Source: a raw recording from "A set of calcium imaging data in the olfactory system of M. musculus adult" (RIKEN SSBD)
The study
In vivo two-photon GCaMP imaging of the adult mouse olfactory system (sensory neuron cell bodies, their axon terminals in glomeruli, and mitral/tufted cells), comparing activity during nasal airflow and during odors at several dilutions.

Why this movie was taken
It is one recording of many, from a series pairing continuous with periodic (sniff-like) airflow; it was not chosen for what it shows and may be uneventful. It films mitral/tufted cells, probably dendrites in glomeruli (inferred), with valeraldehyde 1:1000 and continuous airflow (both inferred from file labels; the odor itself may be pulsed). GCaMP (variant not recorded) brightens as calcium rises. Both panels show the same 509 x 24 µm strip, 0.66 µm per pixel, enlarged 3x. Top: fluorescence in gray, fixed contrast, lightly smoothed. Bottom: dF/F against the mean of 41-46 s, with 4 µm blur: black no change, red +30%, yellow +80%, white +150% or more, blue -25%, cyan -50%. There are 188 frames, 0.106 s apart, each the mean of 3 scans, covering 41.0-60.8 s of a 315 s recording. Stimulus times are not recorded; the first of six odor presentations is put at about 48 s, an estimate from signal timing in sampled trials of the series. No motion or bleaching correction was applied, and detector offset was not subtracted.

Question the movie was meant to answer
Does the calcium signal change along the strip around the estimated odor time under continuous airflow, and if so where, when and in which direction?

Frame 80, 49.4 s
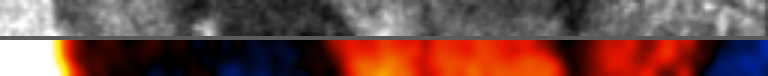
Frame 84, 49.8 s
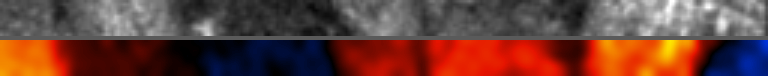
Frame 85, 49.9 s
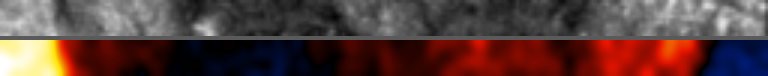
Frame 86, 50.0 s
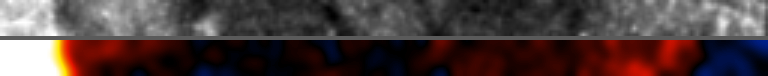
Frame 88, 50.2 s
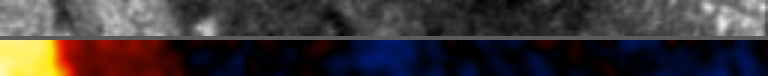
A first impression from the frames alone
Third volley stays in the leading unit while all three followers drop out together. The end unit again reaches the map limit at 50.0 s, but the three followers that joined twice keep losing calcium and are at or below baseline by 50.2 s. A response involving several glomeruli has narrowed to one within about 1.5 s, as if only the most strongly driven unit survives. Falling odor with differing receptor sensitivity, adaptation of follower input, or accumulating inhibition would all fit. The notes say the paired recording repeats this dropout. It matters because odor identity carried by the set of active glomeruli would change from one cycle to the next.

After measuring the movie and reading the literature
Three of four smell patches miss third burst
In a mouse given an odor, four patches of the smell centre lit up in two successive bursts but only the earliest of them clearly lit up in a third, in both recordings checked; the cause is untested, and the odor fading away is a likely part of it.

The tests that would settle the cause come first, because none can be run: no odor trace, sensory-terminal movie, drug condition, dilution series or later presentation is available. What follows is a confirmed pattern with an inferred cause.

Mitral and tufted cells send dendrites into glomeruli, each fed by one receptor type, so the active set of glomeruli reports the odor. In both of two movies, each covering one presentation in the same field, three of three follower patches join two volleys and lack a third, while the end unit fires all three. A simple rise measure would miss a third volley under 30-50% of the first, so I corrected for decay: third-cycle drive is then zero or negative in every follower in both movies, against 2195 and 1259 in the end unit. The first patch may keep weak drive (1.4-2.8 SD), so 'narrowed to one' is too strong.

Could processing have made this? Each frame averages three scans over 0.106 s, too short to erase a 0.6 s volley, and the same averaging passes volleys one and two. The gray panel's light smoothing and 24-um strip cannot remove one volley from whole patches; the 4-um blur affects only the color panel, which I did not measure. Unsubtracted offset and display floor change percentages, not the presence of a rise. The excerpt holds one of six presentations, so generality is untested. Motion was checked only in the left segment.

Why the dropout? Field-wide inhibition does not build up: the nonresponding gap goes -13, -11, +1, though the right region deepens in cycle 2 and is still -6 in cycle 3. Followers may carry some history: after the odor, airflow response is about 20% lower in two of three, in the periodic movie only. The late patch drops out without this loss, so it cannot be the whole cause. The end unit leads in cycle 1 and shows no full fourth volley, fitting a fading odor that only the most sensitive unit still detects. Against a purely static dose account, end responses grow from cycle 1 to 2 as follower drive falls, but follower peaks barely change in the main movie, so that is weak. I favor fading odor plus partly reduced follower responsiveness (about 50%).

The nearest opened paper, PMC8059884, already reports adapting and facilitating glomeruli, and changing relative patterns, over repeated inhalations; feedback contributes (PMC8578712), and later sniffs resemble lower concentrations (PMC4672005). Only this particular instance is left as new. The source paper was not readable.

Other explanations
1. Falling odor plus different sensitivity, no history effect (about 22%). For: leading unit survives, all three followers go together, late patch keeps its airflow response. Against: reduced airflow response in 2 of 3 followers; cycle 1-to-2 divergence (weak, and indicator nonlinearity could contribute).

2. Adaptation or local self-inhibition of followers with odor still steady (about 20%). For: undershoot (second -17, neighbour -22 at 1-2 s in main) and reduced airflow amplitude. Against: late patch shows neither (+5; normal amplitude), yet drops out; the reduction is small next to a complete loss. Not separable from 1 without an odor trace.

3. Accumulating field-wide lateral inhibition (about 6%). Against: in two nonresponding regions of the main movie suppression does not build into cycle 3: gap -13.1, -11.1, +1.4 (null SD 2.5); right region -9.9, -19.8, -6.0 (null SD 2.4, min -3.4). For: the right region did deepen from cycle 1 to 2 and is still below its null range in cycle 3. Periodic: gap to about -27, -25, then +9; right region -31, -29, then +9. These regions are not the followers, so inhibition aimed at the followers is not tested.

4. Artefact of projection, averaging, excerpting, display or motion (about 2%). See report.

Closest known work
Nearest opened: PMC8059884 (passages). Glutamate and MT-cell calcium imaging in mouse glomeruli: successive inhalations of one odor give adapting, facilitating or suppressing responses that differ between glomeruli, and the relative pattern changes from its initial form. Same phenomenon class. Differs: odors of 2-4 s, no all-but-one dropout in the passages read, and at high concentration the most sensitive glomerulus adapts more while others facilitate, the opposite of this case. What is left as new is only the specific instance (two volleys then none in three followers), not the principle.

PMC8578712 (opened, passages): blocking postsynaptic activity reduces adaptation across inhalations, so feedback contributes. Glutamate imaging with drugs.

PMC4672005 (opened, passages): after the first sniff MT responses resemble a 3-10-fold lower concentration. Awake single units.

PMC12236928 (opened, passages): earliest glomeruli and MT cells persist across concentrations, later ones depend on concentration. Compares concentrations, not cycles.

PMC4585128 (not opened; abstract): habituation after 30 s odor reflects reduced peripheral input. Longer timescale.

PMC5719977 (not opened; abstract): mitral cells adapt to continuous background odor.

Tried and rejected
Hidden third volley: injection showed the trough-rise measure is blind below 30-50% of volley 1, so I added a decay-corrected drive estimate, which is zero or negative in all followers. Airflow rhythm (0.598 s) in the periodic movie fitted and subtracted. Cycle peak-to-peak values unreliable at 5.7 frames per cycle, replaced by sinusoid fits. Right-segment motion fit discarded. Earlier claims I narrowed: that only one unit remains (the first patch may persist weakly); that followers clearly shrink from volley 1 to 2 (true of rise and drive, hardly of peaks in main). Main-movie volleys recur every about 0.62-0.67 s although no baseline rhythm stands out at that rate; a pulsed odor is the likely reason, inferred.

